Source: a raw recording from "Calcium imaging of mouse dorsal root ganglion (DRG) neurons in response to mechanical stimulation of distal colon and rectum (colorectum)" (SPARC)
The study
The authors image whole DRGs, ex vivo and still connected to the colorectum, while stimulating the gut mechanically and then chemically, to characterise colorectal sensory neurons and map where they lie in thoracolumbar and lumbosacral ganglia.

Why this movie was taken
It is one of many recordings made across ganglia, mice and stimuli. It shows the T13 DRG of a female mouse (20.1 weeks, zymosan group). VGLUT2 sensory neurons express GCaMP6f (brighter when calcium rises); only a small share of a ganglion's neurons serve the colon. The file name suggests graded colorectal distension (15 to 60 mmHg), but this is not certain, and onset times are not recorded. Top: widefield fluorescence, reduced in size. Bottom: the same field, aligned, showing each spot's rise over baseline relative to its surroundings (black none, white 4%), lightly smoothed in space and time. It hides changes shared by the whole field; focus shifts, movement or debris can light it up, and rings or crescents are probably dust. 175 frames, one in 12 kept, about 35 s (timed from this mouse's other recordings), so brief events can be missed. Scale not recorded. The recording was not chosen for its content and may be uneventful.

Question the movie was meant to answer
Do any neurons in this ganglion change their calcium signal during the recording, and if so, which ones and when?

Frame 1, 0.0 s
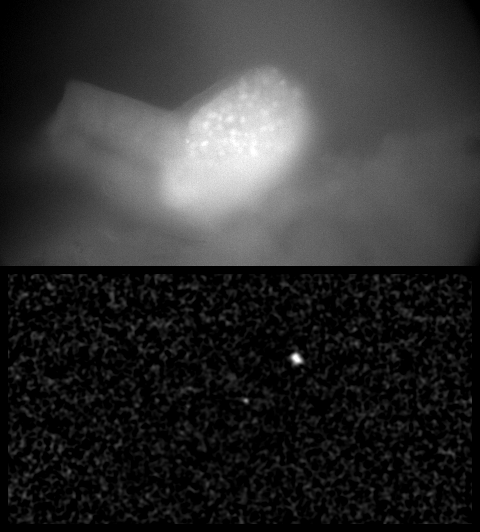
The dorsal root ganglion holds the cell bodies of sensory neurons, each sending one axon branch to the periphery and another to the spinal cord. At T13, a small minority innervate the colorectum, reached in mice mainly through splanchnic nerves. Stretching the gut wall opens mechanosensitive channels in their endings; spikes travel toward the cord and can invade the soma, where voltage-gated channels admit calcium and GCaMP6f brightens. The experiment asks which somata respond to gut stimulation, here in a zymosan-group mouse; zymosan is used elsewhere to sensitise colonic afferents.

The ganglion sits as an oval swelling on a thick nerve or root trunk. Many VGLUT2 neurons appear as bright round somata on its upper face, but that resting brightness reflects indicator level, focus and basal calcium, not firing. The lower part is a blurred glow, so activity there could be missed.

One soma-sized spot near the ganglion margin farthest from the trunk is already well above its baseline, probably a neuron with raised calcium from ongoing firing or an event begun before recording. A second, much fainter spot lies among the central somata and is only tentative. Debris or a focus shift remains possible until the signals' time courses emerge. The other resolved neurons show no clear rise.

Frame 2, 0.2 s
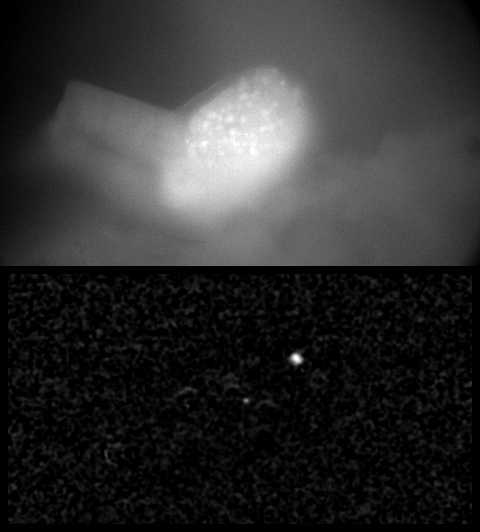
The ganglion's activity pattern did not visibly change over these 0.2 s. The soma-sized spot near the far margin still holds calcium well above its baseline, with no clear further rise or fall. This does not show that the neuron is still firing: GCaMP6f decay and slow calcium clearance from a large sensory soma can keep the signal up for this long after the last spike, and the map's smoothing in time also links neighbouring frames.

The faint spot among the central somata recurs in the same place, which makes random noise less likely, but it remains too weak to call a response. Thin arcs now showing faintly near the trunk side and beyond the ganglion are not shaped like filled somata and are probably dust shadows, so they add no active neurons. The other resolved neurons stay at baseline.

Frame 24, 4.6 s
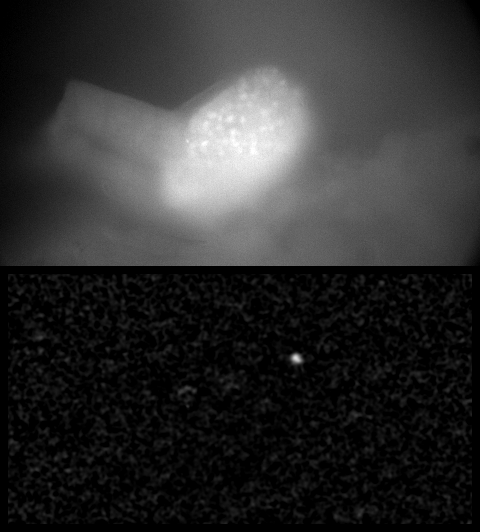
The neuron near the far margin is now slowly losing calcium. Its soma-sized signal stays in place and fades gradually over about 4 s, from the top of the map's range to somewhat below it, while remaining clearly above baseline. Because the map clips at 4%, the true peak and the full size of the fall are unknown. In DRG somata GCaMP6f usually returns to baseline within 1 to 2 s of a spike [PMC6513768], so a decline this slow suggests that cytosolic calcium is still raised. Probably either firing is continuing at a lower rate, or pumps and mitochondria are slowly clearing an earlier load. Focus drift is unlikely, because the tissue around it shows no matching change.

The faint central spot fades into the background by about 1.6 s, as the tail of a small calcium transient would. Another weak, compact spot comes up at about 1.4 s at the edge of one of the brightest somata, where the resolved cells give way to the blurred lower ganglion, and is gone by about 3.5 s. It is close to 1% of baseline, with no tissue shift at the time, so a small transient in one neuron is possible but tentative. The arc on the trunk side only flickers, as expected of dust.

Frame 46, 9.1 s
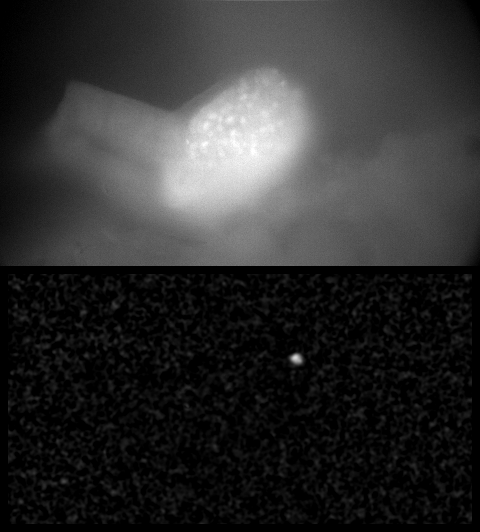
The neuron near the far margin has stopped losing calcium, and its level now wavers instead of falling. Its signal dips by about a seventh to reach a low near 5.6 to 6 s, climbs back by about 7 s, then stays near or slightly above its 4.6 s level, in the same place and still filling a soma-sized spot.

This weakens the idea that the cell was simply clearing an earlier load, because passive recovery should have continued toward baseline. Probably spikes keep admitting calcium about as fast as it is extruded, as in a slowly adapting afferent that keeps firing during a maintained stimulus, or in a spontaneously active neuron. Slow release from mitochondria could also prolong it. The tissue shifts slightly as the signal recovers, which could add a little to the dip and rise but cannot produce the plateau. Without stimulus times, the plateau cannot be tied to gut distension. Movement of the bright ganglion edge should light up a strip along the margin rather than one compact spot.

The trunk-side arc fades by about 8 s, and no other resolved neuron joins in, so any activity remains confined to one cell.

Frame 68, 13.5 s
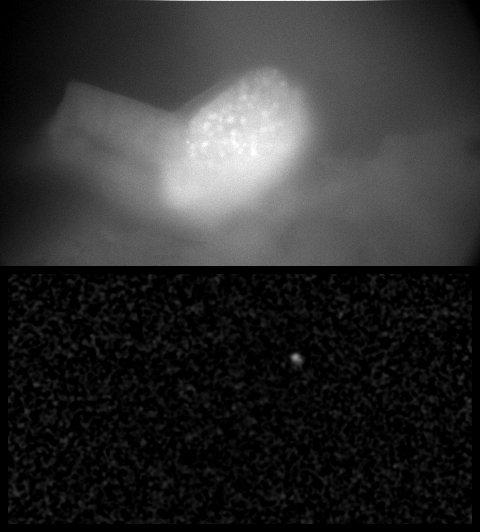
The neuron near the far margin is losing calcium again, but in steps and with a recovery. Its soma-sized signal falls from roughly four-fifths of the map's range to just over half by about 10.7 s, climbs back to about three-quarters near 11.9 s, then drops to just over half again by about 12.9 s, still clearly above baseline.

A cell that had stopped firing and was only clearing calcium through pumps and mitochondria would not regain it. Intermittent spiking fits better: each bout readmits calcium, while the mean level falls as the afferent adapts or its drive wanes. The map cannot resolve the spikes. The tissue shifts by a fraction of a pixel around 11 to 12 s, but that is too little to account for a change of about 1% of baseline at this site.

From about 11.9 to 12.7 s a faint spot shows at the edge of a bright soma beside the blurred lower ganglion, in the same place as the one near 2 s. Its return favours a small, repeated transient in one neuron. It coincides with the trunk-side dust arc strengthening, though, so a slight tissue shift against a very bright soma remains possible.

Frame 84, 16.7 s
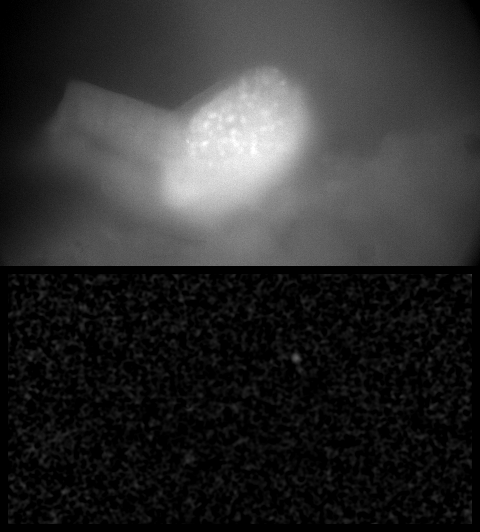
The neuron near the far margin keeps losing calcium, but it is recharged on the way down. Its signal drops from about three-fifths of the map's range at 13.5 s to barely above background at 15.1 to 15.3 s, then recovers to about two-fifths by 16.7 s, in the same place.

Simple clearance by pumps and mitochondria would not produce the rebound. A few new spikes readmitting calcium is the likelier cause: the tissue around the soma does not brighten with it, and shifts of the size seen here are too small to restore the spot. The rebound is only 1 to 2% of baseline, and spikes themselves are not resolved.

The small spot at the edge of a bright soma, beside the blurred lower ganglion, comes back for a third time from about 13.9 s and fades by about 15 s. Repeated small transients in one neuron are possible. It stays near 1% on a very bright soma while the tissue is shifting, so it is not firm recruitment. By about 16.5 s a very faint, broad patch appears in the blurred ganglion near the trunk, as a deeper, out-of-focus neuron might, but it is close to noise.

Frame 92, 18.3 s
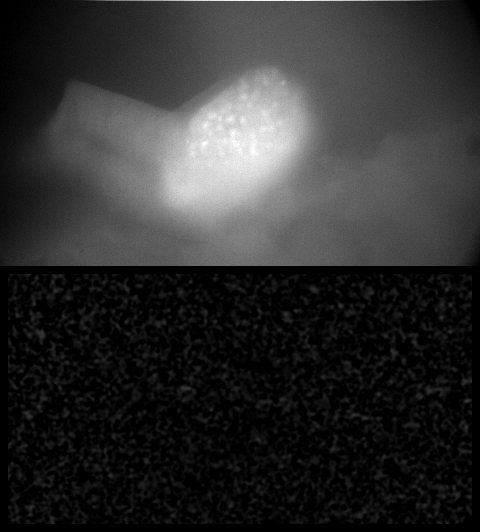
The neuron near the far margin gains calcium once more and then loses most of it. Its soma-sized signal grows to about half of the map's range near 17.3 s, falls quickly from about 17.5 s, and is barely separable from background by 18.1 to 18.3 s.

A rise over about 2 s followed by a loss within a second suits a short bout of spikes that ends, with pumps then pulling calcium down and GCaMP6f dimming with it. The recorded field shifts slightly at about 18 s, but by a fraction of a pixel, and the tissue around the soma does not change with it, so movement or blur is an unlikely cause. The signal has probably not reached its true baseline: the spot is still about 1% brighter than expected, which the map barely shows.

No other resolved soma rises above flicker, and the very faint, broad patch in the blurred ganglion near the trunk fades, so nothing clearly suggests recruitment.

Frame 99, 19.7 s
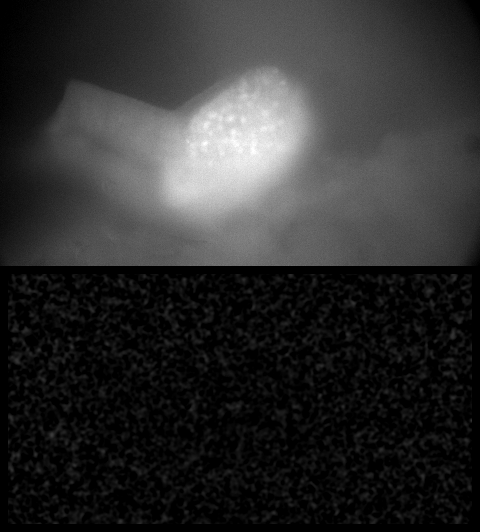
The neuron near the far margin takes on calcium briefly, then loses it again. Its spot reappears in the same place at about 18.5 s, is clearest at 18.7 s, weakens by 18.9 to 19.1 s and is lost in the background from 19.3 to 19.7 s.

A rise and fall within about a second suits a few spikes admitting a small pulse of calcium, about 1% of baseline, and fits the indicator's recovery in DRG somata. This is the latest of several small rebounds on a falling signal, and each is smaller than the one before. An afferent firing in intermittent, waning bouts would look like this. Tissue movement is a weaker explanation, because the surrounding tissue does not rise and fall with the spot and the resolved somata do not measurably blur.

The trunk-side arc flickers until 19.5 s and then fades, as expected of dust. No other soma rises above flicker, so no recruitment is evident.

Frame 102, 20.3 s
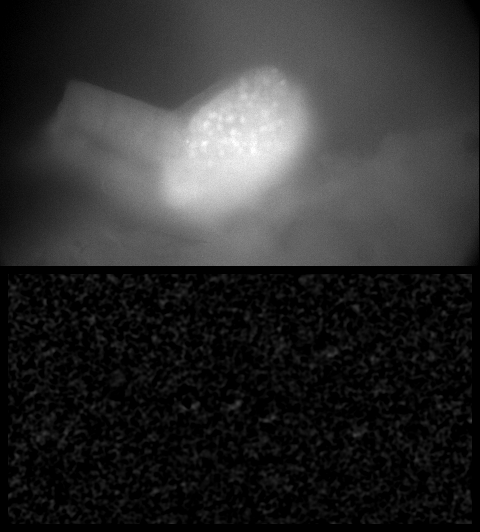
The neuron near the far margin is close to its calcium baseline, and no other neuron clearly becomes active. Its spot stays lost from 19.9 to 20.3 s. A residue of somewhat under 1% may remain, too small for the map to separate from noise, so this looks like the tail of recovery rather than a signal hidden by blur.

At 19.9 s two faint marks appear together, one at the trunk-side edge of the resolved somata and one among the lower central somata, and both persist to 20.3 s. Two neurons could share an input and fire together, but the marks are weak, short crescents or streaks rather than filled somata, and similar patches show beyond the ganglion, where there are no resolved cell bodies. Probably the tissue has moved slightly relative to fixed dust shadows, so this is not recruitment.

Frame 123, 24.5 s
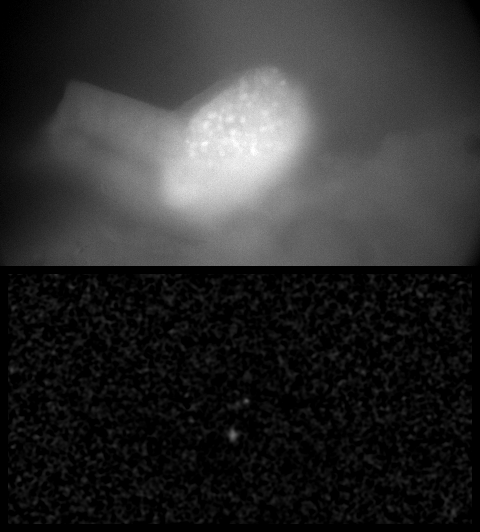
A second neuron probably begins to load calcium just below the lower edge of the resolved somata. Little stands out there at 22.5 s, but a compact, soma-sized signal appears at 23.1 s, strengthens by 23.7 s and holds at 24.5 s at roughly half of the map's range. A rise within about a second followed by a hold suits a burst or train of spikes opening voltage-gated calcium channels faster than pumps can clear the load. What triggered it, gut distension or spontaneous firing, cannot be told.

The weak crescents among the somata have largely faded by 24.5 s while this spot persists, so the tissue shift behind them is an unlikely cause. Debris is still possible.

The small spot among the central somata, raised at the start of the recording, returns in exactly the same place at about 21 to 21.8 s and again by 24.3 to 24.5 s, each time by about 1% of baseline. That makes repeated small transients in one neuron more credible, although a dust crescent reaches close to it during the first of these.

The far-margin neuron stays below the map's detection limit and settles at baseline by about 22 to 23 s, so it has probably truly recovered.

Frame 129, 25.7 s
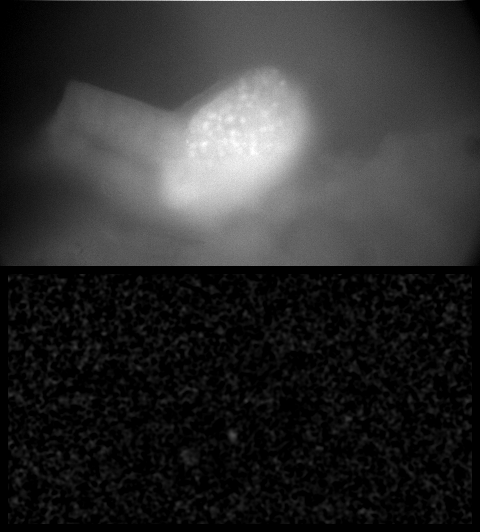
The second neuron, just below the resolved somata, does not hold its calcium load steadily. Its signal falls from over two-fifths of the map's range at 24.5 s to about a fifth by 24.9 to 25.3 s, then climbs in the same place to nearly three-tenths by 25.5 to 25.7 s. It never fully returns to baseline in between. Two bouts of spikes, with pumps clearing part of the calcium between them, would fit GCaMP6f's recovery over a second or so. The recorded field shifts slightly over this interval, but this site is in smooth, blurred tissue where such a shift changes brightness very little, so a focus or movement cause is less likely.

A dim patch, broader than a resolved soma, emerges in the blurred ganglion near the trunk by 25.5 s and is clearer at 25.7 s. A deeper neuron gaining calcium would look spread out like this. The patch stays under 1% of baseline, so recruitment is only tentative.

The central spot weakens but is still faintly present at 25.7 s, while the far-margin neuron stays undetectable.

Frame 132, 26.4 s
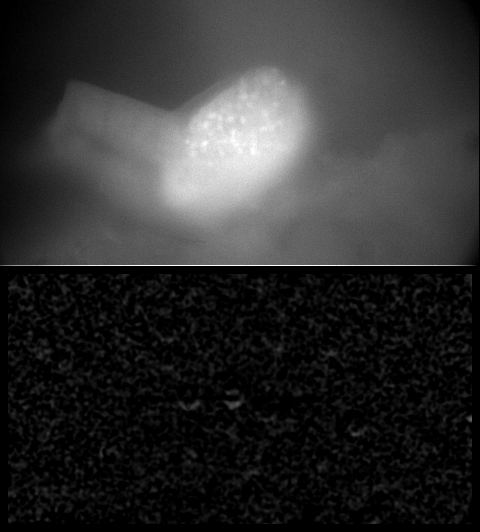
The second neuron, just below the lower edge of the resolved somata, is losing the last of its calcium rise. Its signal holds to 25.9 s, dims at 26.1 s and is lost by 26.4 s. GCaMP6f can dim this fast once spikes stop and pumps lower calcium. The recorded field also shifts at 26.4 s, but a shift this small would barely change brightness in that smooth part of the ganglion, so real recovery is the likelier reading and two bouts of firing remain a reasonable account. The small central spot fades over the same interval. The two cells could share an input, but one coincidence between weak signals does not show it.

The shift does bring back crescents at the trunk-side edge and among the lower central somata, with another beyond the ganglion where no cell bodies are resolved. They are not filled somata and fit tissue moving past fixed dust, so they do not show recruitment.

The broad patch in the blurred ganglion near the trunk is weaker and hard to separate from flicker. The far-margin neuron stays undetectable.

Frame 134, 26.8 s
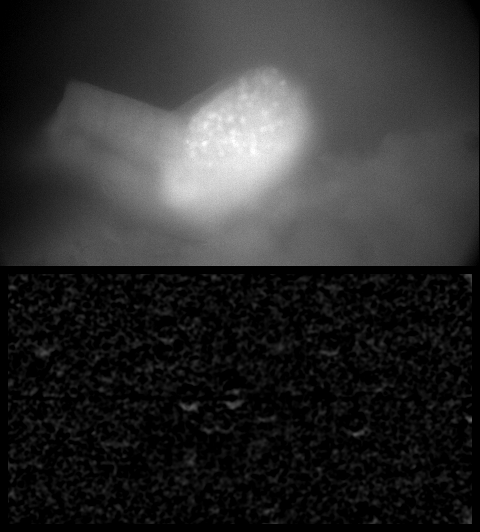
No neuron shows a convincing calcium rise over this 0.4 s. The second neuron, just below the lower edge of the resolved somata, is back in the background, so its pumps have probably returned calcium close to baseline. A faint, streaky pair of marks forms by 26.8 s, but beside that cell on its trunk side rather than over it, so it does not show the neuron firing again.

The crescents at the trunk-side edge and among the lower central somata bow the same way as others beyond the ganglion, where no cell bodies are resolved. Active neurons would brighten across their somata, with no shared orientation. This supports tissue moving past fixed dust shadows.

The broad smudge in the blurred ganglion near the trunk is faintly present in the same place as before. It is too weak to count as a deeper neuron holding calcium, but its staying in place keeps that possibility open. The far-margin neuron remains undetectable, consistent with lasting recovery.

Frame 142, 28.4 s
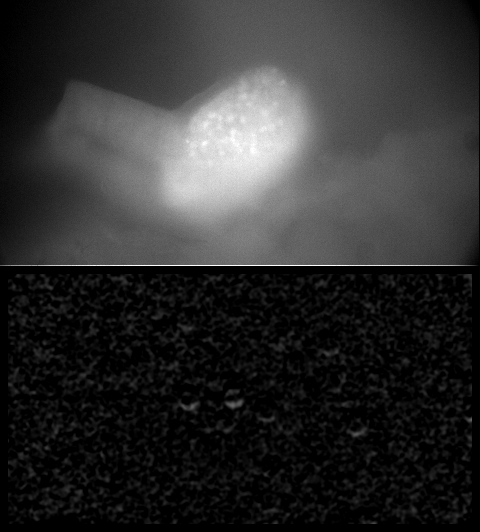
No resolved neuron gains detectable calcium over these 1.6 s, so the ganglion looks quiet at this sensitivity. The second neuron, just below the resolved somata, has now been undetectable for about 2 s, longer than the indicator usually needs to recover in DRG somata. Its pumps have therefore probably returned calcium close to baseline. The streaky marks beside it, toward the trunk, persist without a filled spot forming on the cell itself.

The crescent among the lower central somata has a thin arc opposite it around a dark centre. A neuron loading calcium would brighten across its soma, so this ring-like shape further supports displaced dust shadows over recruitment.

The smudge in the blurred ganglion near the trunk fades after about 27.2 s, leaving no evidence of a deeper neuron staying active there. The far-margin neuron remains undetectable.

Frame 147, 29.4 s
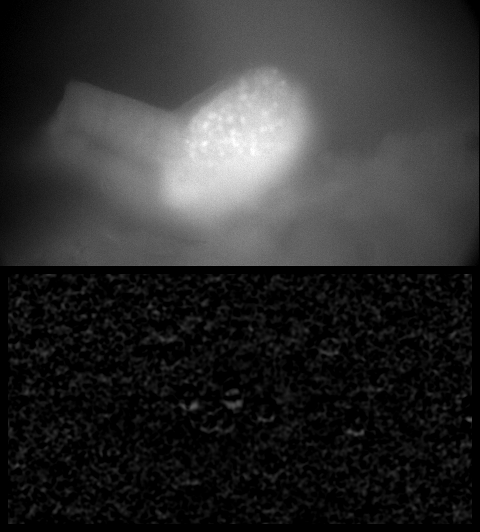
No neuron shows a new calcium rise over this second, so the ganglion still looks quiet at this sensitivity. The second neuron, just below the resolved somata, stays at background about 3 s after its signal was lost, so it has probably returned close to baseline. Beside it, toward the trunk, a thin, scalloped pair of arcs remains. A soma refilling with calcium should brighten across its whole body, so these arcs do not indicate renewed firing.

From about 29.0 s, faint arcs with the same downward bow stand out more beyond the ganglion, above the trunk, where no cell bodies are resolved. This further supports tissue and its background moving past fixed dust shadows, rather than several neurons being recruited together.

The far-margin neuron remains undetectable, consistent with lasting recovery, and no deeper neuron stands out in the blurred ganglion.

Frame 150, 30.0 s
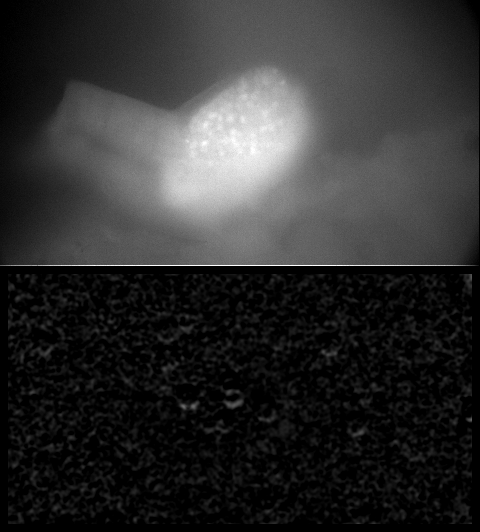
No resolved neuron shows a new calcium rise over these 0.6 s. The second neuron, just below the resolved somata, stays at background, as expected once pumps hold calcium near baseline. The scalloped arcs beside it, the ring-like mark among the lower central somata and the crescents beyond the ganglion persist, and their shapes still fit dust rather than cells.

A dim, smooth patch, broader than a resolved soma, is just discernible at 30.0 s in the blurred ganglion on the side away from the trunk. It is well apart from the patch seen near the trunk around 25.7 s, so it is not that one returning. A deeper neuron loading calcium would look spread out by scattered light, and this patch lacks the crescent shape of the dust marks. However, it barely exceeds flicker, so it becomes evidence of firing only if it strengthens in place.

The far-margin neuron remains undetectable.

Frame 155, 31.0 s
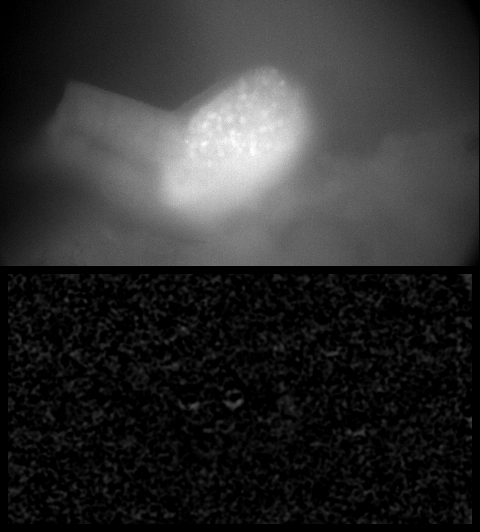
No resolved neuron takes on new calcium over this second. The crescents hold through 30.8 s, then weaken together by 31.0 s at the trunk-side edge and beyond the ganglion, with the ring-like mark among the lower central somata least affected. Neurons recovering independently would not be expected to dim alongside marks where no cell bodies are resolved, so this fits tissue settling back against fixed dust shadows.

The second neuron, just below the resolved somata, stays at background as those marks fade, which agrees with its calcium having returned near baseline.

The faint patch seen at 30.0 s does not strengthen in place. A similarly faint, broad glow is clearer by 30.8 to 31.0 s, closer to the resolved somata on the ganglion side away from the trunk. Brightness there has been creeping up for about 3 s, by under 1%. A deep, out-of-focus neuron gaining calcium slowly is possible, but so is a small focus drift. The far-margin neuron remains undetectable.

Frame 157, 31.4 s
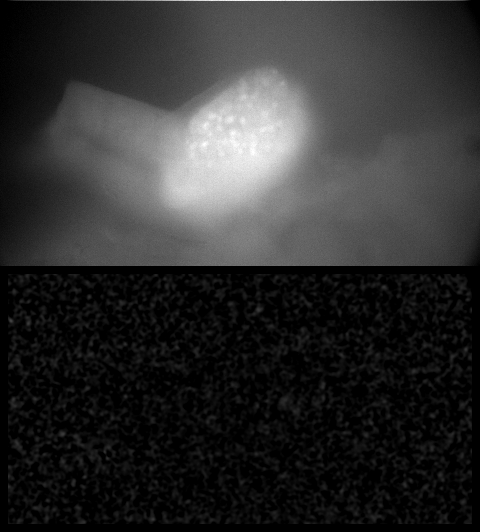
The second neuron, just below the resolved somata, stays near baseline calcium. By 31.2 s the crescents and the ring-like mark among the lower central somata have vanished together, as the recorded field shifts slightly, and no filled spot returns by 31.4 s. The cell has probably stopped firing and its pumps have cleared the load. The abrupt joint loss of the marks also supports movement against dust, not recruited neurons, as their source.

The faint, broad glow on the ganglion side away from the trunk stays in place through 31.4 s while the dust marks disappear, so it does not share their cause. A deeper neuron with slightly raised calcium is possible, but the glow stays under 1% and barely exceeds flicker. The far-margin neuron remains undetectable.

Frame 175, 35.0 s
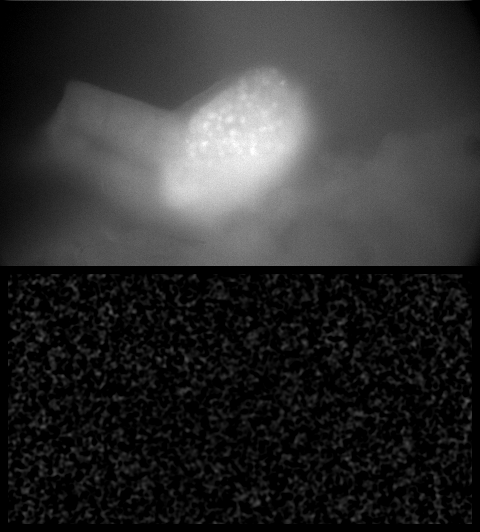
A third neuron probably fires a short burst near the end of the recording. A compact, soma-sized signal, absent at 33.2 s, is faint at 33.4 s, peaks at 33.8 s at roughly half the map's range, is weak by 34.4 s and is lost by 34.8 to 35.0 s. Rapid calcium entry followed by clearance within about a second suits GCaMP6f, and no crescents accompany it, so movement is a weaker explanation. It lies toward the trunk, where the resolved somata give way to the blurred lower ganglion, several soma diameters from the second neuron, so it is a different cell. In this mouse's mucosal-shear recording of the same ganglion, a soma at the same place starts strongly raised and recovers over several seconds, which makes passing debris unlikely here.

The faint, broad glow on the side away from the trunk lingers to about 34 s and weakens by 35.0 s, still under 1%, so a deeper active neuron remains unproven. The far-margin neuron stays undetectable, although stronger grain at 35.0 s could hide a weak signal.

Overall, activity is sparse and not synchronous: one long, waning signal, two brief ones in separate neurons and a few tentative flickers. Without stimulus times, none can be assigned to the colorectum.

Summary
DRG neurons carry signals from the periphery to the spinal cord. Spikes that invade the soma open voltage-gated calcium channels and brighten GCaMP6f, and pumps and mitochondria then clear the calcium. In this T13 ganglion nearly all resolved somata stayed near baseline.

One probable neuron at the margin farthest from the trunk began with raised calcium, above the map's 4% ceiling (about 7% over its late level). It fell unevenly, with recoveries near 7, 12, 17.3 and 18.7 s, was lost from the map by 19.3 s and settled at baseline by about 22 to 23 s. The tissue around it did not change with it.

A second probable neuron, just below the resolved somata, rose from about 23.1 s, dipped near 25 s, partly recovered, and was lost by 26.4 s. A third, toward the trunk and several soma diameters away, rose at 33.4 s, peaked at 33.8 s and was gone by 35.0 s. Crescents from 19.9 s, and again from 26.4 to about 31 s, sit where the same marks appear in another recording and are dust, so they are not counted as activity.

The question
Yes, with limits: three sites probably changed calcium. The far-margin soma was raised from 0.0 s and declined until about 22 s (clear at 0.0 s, weaker at 16.7 s, absent at 24.5 s). The second soma was raised from about 23.1 to 26.1 s (clear at 24.5 s). The third, a different cell, was raised from about 33.4 to 34.4 s. Two more sites are tentative: a small central spot (0 to 1.6 s, about 21 to 21.8 s, and 24.3 to 26 s) and a spot at the edge of a bright soma (about 1.4 to 3.2, 11.9 to 12.7 and 13.9 to 14.9 s). The marks at 29.4 s are arcs rather than filled somata, so they do not show recruitment. The first signal's onset was missed, and the blurred lower ganglion could hide responders. Without stimulus times, no cell can be identified as a colorectal afferent.

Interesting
1. The far-margin signal took about 20 s to decline, although GCaMP6f in DRG somata usually recovers within 1 to 2 s of a spike [PMC6513768], and it rebounded several times. Intermittent, waning firing is the likeliest cause; slow clearance alone would not rebound. Light onset or bleaching peculiar to this soma is unlikely, because it shows no such decline in the mucosal-shear recording of the same ganglion. Confidence that it is neuronal: high; that it is waning firing: moderate. Test: record spikes in the same cell while imaging at full rate.

2. The central spot was raised at the start and twice later in the same place, by about 1 to 2% of baseline, so one neuron may produce repeated small transients. Confidence: low to moderate, because a dust ring lies close by. Test: extract that soma's trace from every raw frame, with motion correction and neighbouring controls.

3. The second and third neurons signalled briefly, unlike the first. The third cell's position is also strongly active at the start of the mucosal-shear recording, so it may fire spontaneously or be driven by more than one stimulus. Confidence that it is the same neuron: moderate; the cause is unknown. Test: repeat with logged distension and shear, colon retrograde tracing, and nerve block to separate gut-driven from soma-generated firing.

